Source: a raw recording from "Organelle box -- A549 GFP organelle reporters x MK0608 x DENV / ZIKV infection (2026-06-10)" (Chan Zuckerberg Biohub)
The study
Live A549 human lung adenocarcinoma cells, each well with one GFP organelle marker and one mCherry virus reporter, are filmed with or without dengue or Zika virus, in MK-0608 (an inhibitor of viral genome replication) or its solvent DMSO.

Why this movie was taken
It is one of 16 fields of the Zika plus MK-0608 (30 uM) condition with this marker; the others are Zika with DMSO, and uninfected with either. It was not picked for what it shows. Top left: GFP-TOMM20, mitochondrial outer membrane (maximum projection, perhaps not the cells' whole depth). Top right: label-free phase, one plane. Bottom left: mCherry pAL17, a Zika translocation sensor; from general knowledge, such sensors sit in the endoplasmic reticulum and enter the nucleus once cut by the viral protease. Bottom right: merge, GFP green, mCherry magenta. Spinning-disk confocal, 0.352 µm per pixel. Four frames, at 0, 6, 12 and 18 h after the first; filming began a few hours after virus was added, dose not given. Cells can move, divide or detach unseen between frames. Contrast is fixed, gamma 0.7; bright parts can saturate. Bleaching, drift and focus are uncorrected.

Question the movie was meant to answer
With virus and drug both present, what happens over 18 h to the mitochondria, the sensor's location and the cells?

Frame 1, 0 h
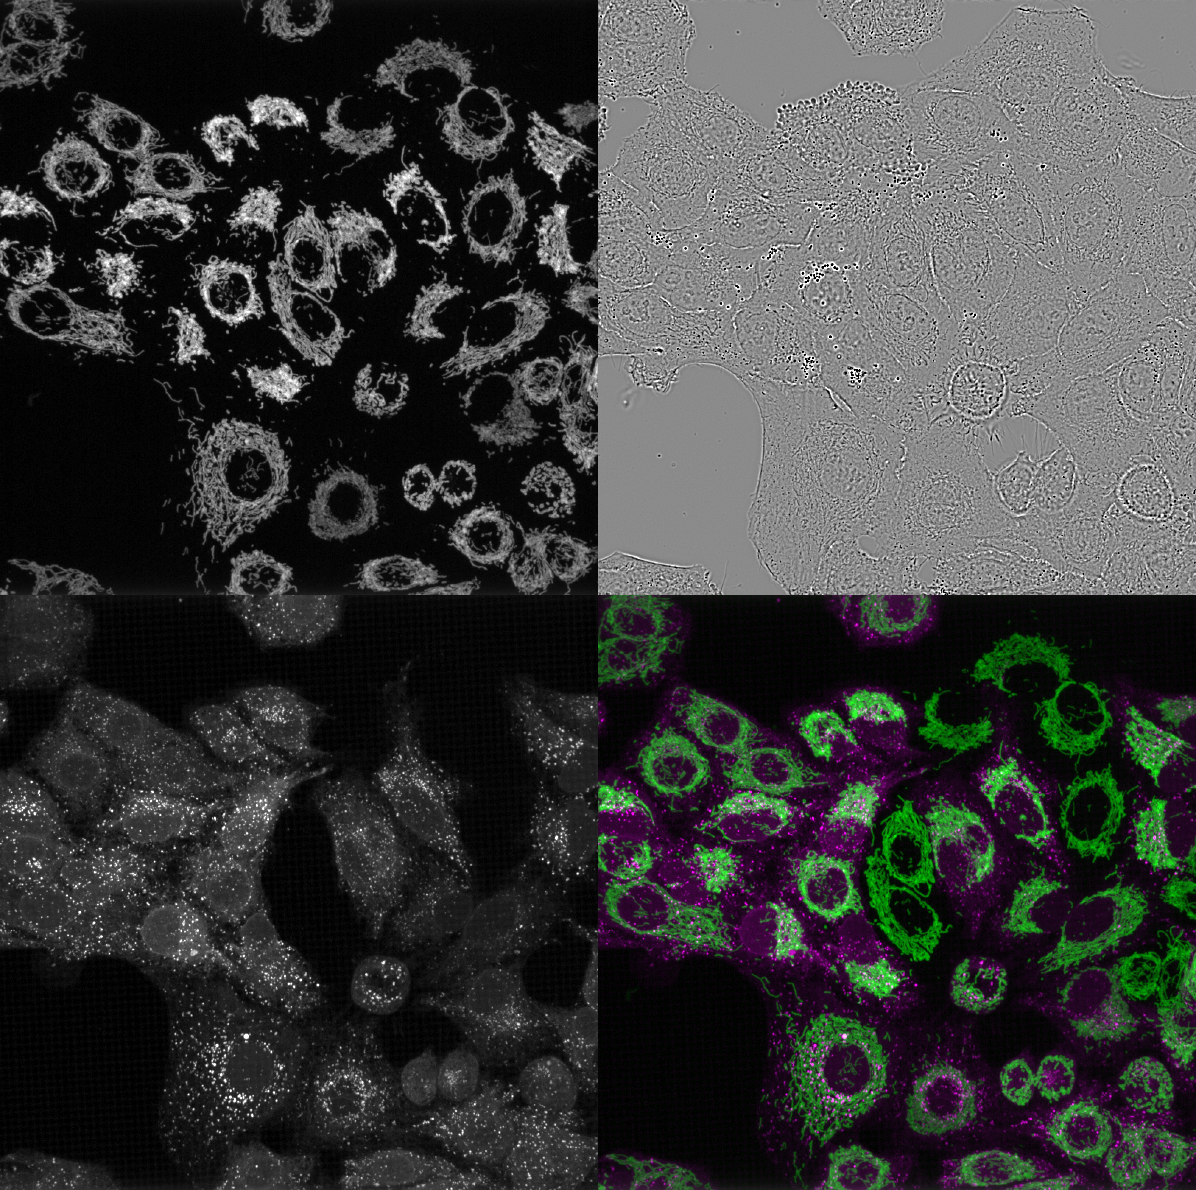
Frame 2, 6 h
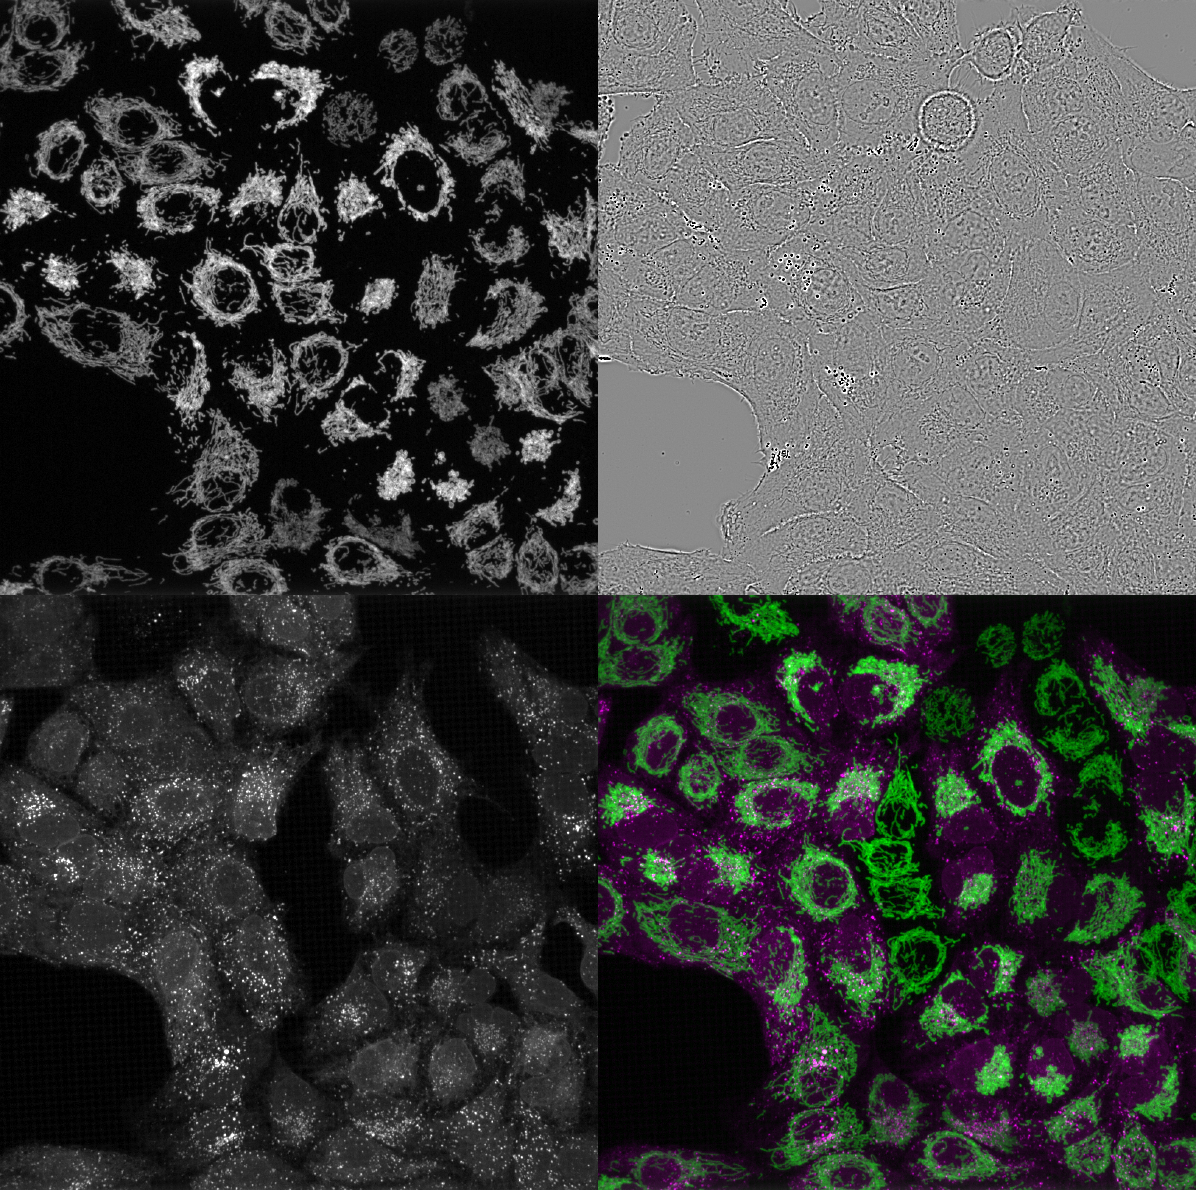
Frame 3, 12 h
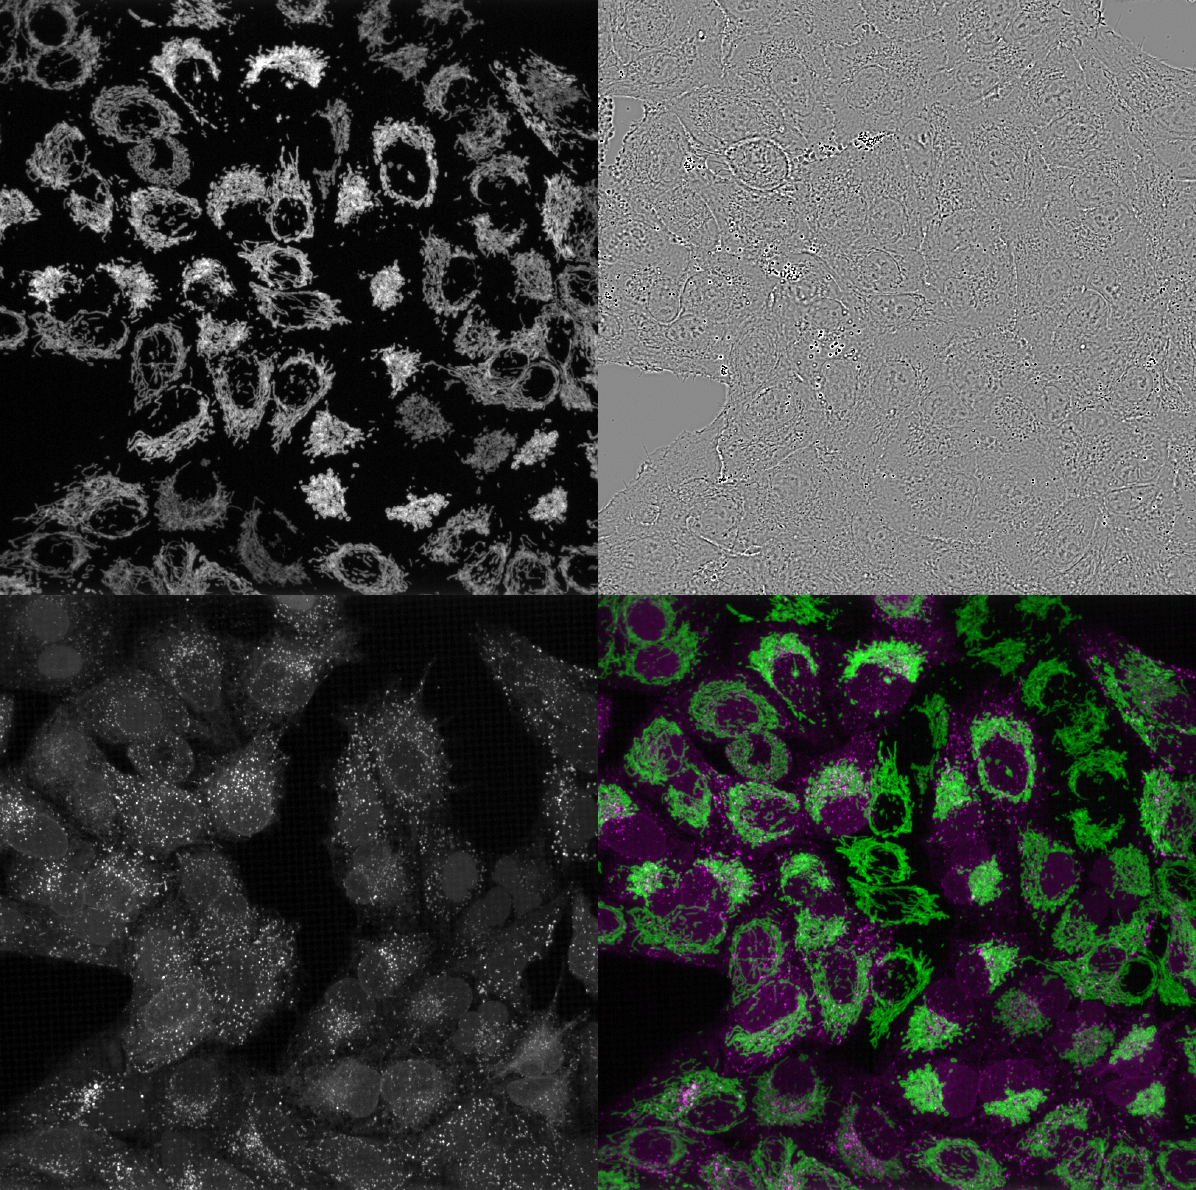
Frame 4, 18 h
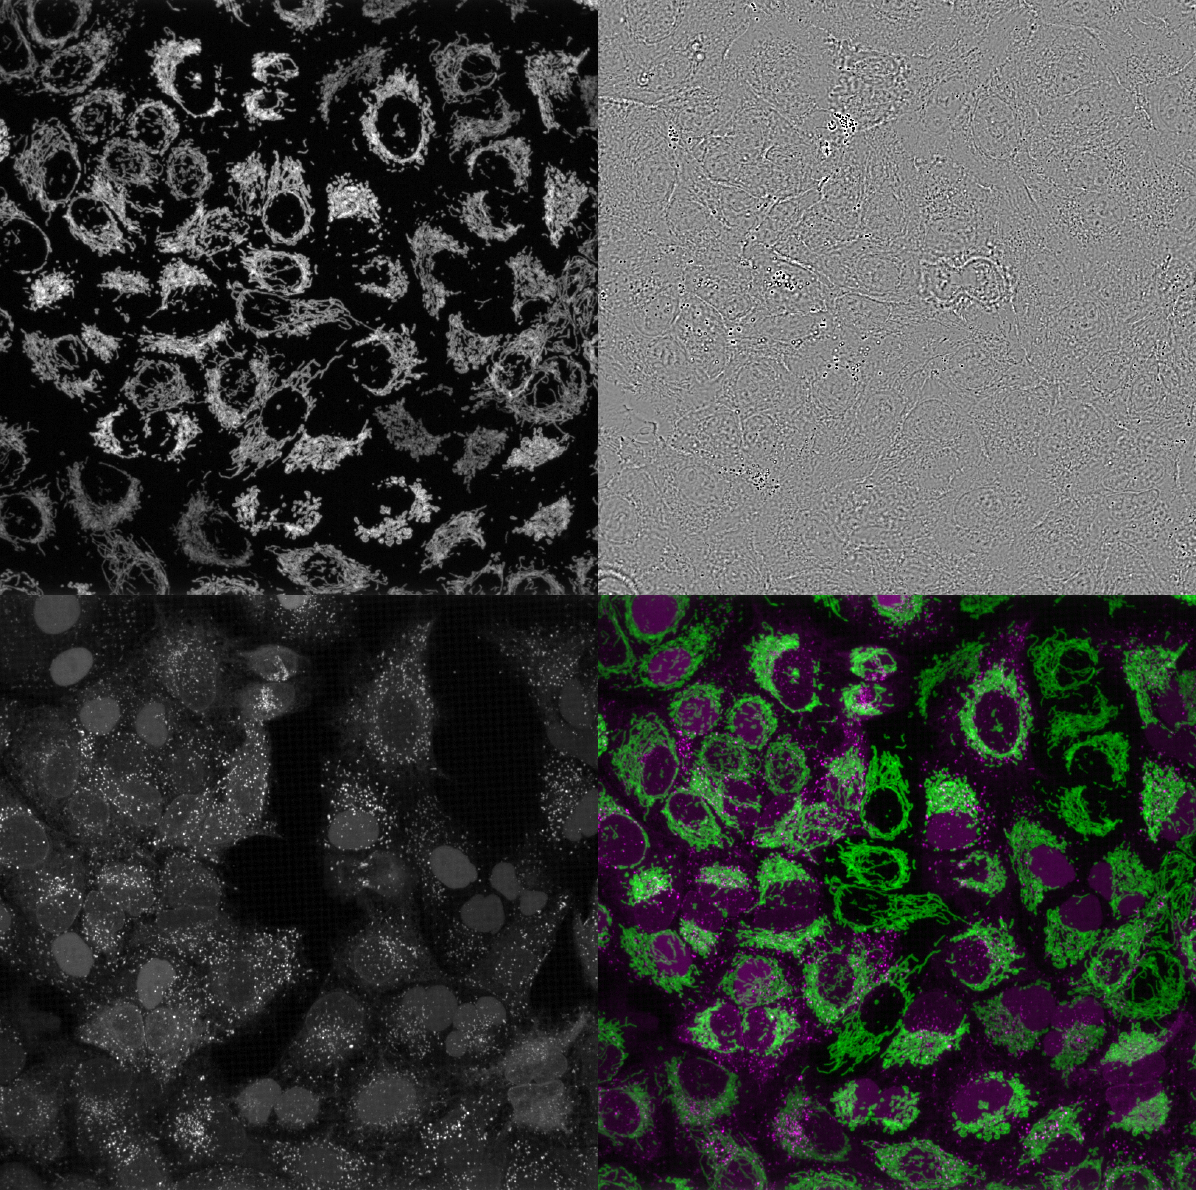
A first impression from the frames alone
Swollen, rounded mitochondria may run in one sister pair and last at least 12 h without killing the cells. Frames: two small touching round cells at 0 h have short ring-arranged mitochondria. At 6 h two adjacent cells at nearly the same place hold tight clumps of rounded mitochondria. At 12 and 18 h two such cells remain, move apart and shift together toward the open edge, and by 18 h both have smooth mCherry in the nucleus. The notes treated the pair and the swollen cells separately; the continuous position suggests one lineage (inference, because 6 h gaps prevent secure tracking). If so, the trigger was probably inherited, for example one infected mother, or arose at division. The swelling then outlasts normal post-mitotic recovery, since mitochondria usually re-fuse within a few hours. It is also not promptly lethal: by 18 h the clumps loosen and curve around the nuclei.

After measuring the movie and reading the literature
Swollen mitochondria in two possible sister cells
In one Zika-exposed, drug-treated field, a dividing-looking pair at the start is followed 6 and 12 h later by two nearby cells with swollen round mitochondria, and one of the two still shows this at 18 h with an intact nucleus, but kinship, cause and any link to infection are untested.

What cannot be tested comes first: with four frames 6 h apart, kinship, infection, membrane potential and the moment of swelling are out of reach, and sister pairs were not followed in control wells.

Mitochondria break into short rods when a cell divides and normally rejoin by about the end of cytokinesis (review PMC8595210). Swollen globules many hours after a division would be unusual. At 0 h two small round cells touch at a narrow bridge, in fluorescence and phase, with rod-like mitochondria. At 6 h, with clump centres within about 9 µm of those places, two cells hold tight clumps of hollow-looking globules. At 12 h two such cells lie with nuclei touching. At 18 h the right cell is intact, its globules curved round the nucleus. At the left cell's place are two smaller touching nuclei or lobes, mostly with short rods. Swelling is thus seen in 2 of 2 cells at 6 and 12 h and clearly in 1 of 2 at 18 h, in one pair of one movie.

The measurements are mixed. A classifier trained on the right cell puts the left at the 92nd, 96th and 48th percentile of 2,350 regions, and uninfected regions score higher than it. Four size measures failed on dense clumps. The nuclei do not separate steadily: they are closer at 12 h than at 6 h (by eye).

'One sister pair' is too narrow. A second rounded cell at 0 h is followed by two cells with milder rounding lasting to 18 h. Milder clumps occur in all five other movies, uninfected included; an equally swollen pair is in 0 of 5 by eye. Reporter load is only a weak cause: the pair is at the 70th brightness percentile at 0 h and the 98th-99th only after clumping.

Infection is not shown as the cause. mCherry over the nuclei is about as strong at 0 h (0.10, 0.16) as at 18 h (0.12-0.15), and rounding confounds it. One Zika field without drug gives mostly small fragments; one drug-only field mostly tubules.

The maximum projection makes clumps look solid and inflates widths, but hollow globules at the edges and in the loosened 18 h cell are unlikely to be made by it.

The nearest opened paper, PMC7785723, already reports swollen puncta in Zika-infected neural cells, and PMC5320486 spherical mitochondria under stress. What is left is a candidate shared state in one probable sister pair, cause undetermined. Frames every few minutes, and pairs counted in uninfected wells, would decide.

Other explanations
1. Zika-induced swelling from one infected mother, about 20%. For: swollen puncta reported in Zika-infected neural cells (PMC7785723); nuclei look filled with sensor at 12-18 h. Against: drug present; no clear rise in nuclear mCherry; one Zika+DMSO field with brighter sensor nuclei shows mostly small fragments by eye. Infection of these cells was not tested.
2. Drug effect on mitochondria, about 5%. For: antiviral ribonucleosides and mitochondrial RNA polymerase (abstracts). Against: one uninfected+drug field has mainly tubules.
3. Unrelated neighbours, about 20%. For: other bright clumped cells nearby, 6 h gaps, left-cell mismatch at 18 h. Against: near-identical position at 6 h, touching nuclei at 12 h.
4. Projection, gamma or saturation exaggerating ordinary short mitochondria, about 5% for the whole phenotype. Stacking does make the clumps look solid at 6 and 12 h and inflates widths there. Against: separate hollow globules at clump edges and in the loosened 18 h cell, beside sharp tubules in the same image.

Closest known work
Nearest, opened (passages): PMC7785723, Zika-infected neural stem cells and SNB-19 show short rods and swollen puncta at 24 h, and swollen mitochondria by EM. Same: swollen, fragmented mitochondria after Zika exposure. Differs: neural cells, one 24 h time point for the morphology read, no lineage in the passages read, linked to cell death, infection shown by staining. Opened (passages): PMC5320486, spherical 'mitospheres' within 4 h of oxidative stress, before caspase-3 activation; same shape class, different cause, and one cell here stays intact. Opened (passages): PMC8595210, review: fragmentation in mitosis, fusion from telophase, network by the end of cytokinesis; some cortical daughters retain high fission; Miro/CENP-F loss gives perinuclear clustering in daughters; no swollen globules lasting 12 h in the passages read. Abstracts only: PMC10539660 (Zika NS4A, fission, trophoblasts), PMC8186483 (Myo19), PMC8301041 (Tom20 gradients after division), PMC3499576 and PMC4750701 (ribonucleosides), PMC9640912 (flavivirus reporter). Left as new: only the candidate pairing and the 6-12 h duration, in one pair.

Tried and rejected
Ring-template matching, granulometry and LoG ratios, radial globule diameters and distance-transform widths did not single out the swollen cells, because clumps and tubule bundles merge into wide objects; their nulls do not count. Their values for and against: granulometry put the pair at the 91st percentile at 6 h and 93rd-98th at 12 h, but the left cell at the 8th at 18 h. Fraction of skeleton over 1.8 µm: 0.22/0.14 at 0 h, 0.62/0.49 at 6 h, 0.72/0.70 at 12 h, right cell 0.48 and left 0.22 at 18 h, but tubular neighbours gave 0.71 and 0.67. The classifier trains on one cell. A nuclear-mCherry counter gave 9-23 in uninfected and 17-23 in the main field, so failed its control; right nucleus to ring 1.00 at 18 h is not interpretable for the same reason. Searches in checks gave no direct match.

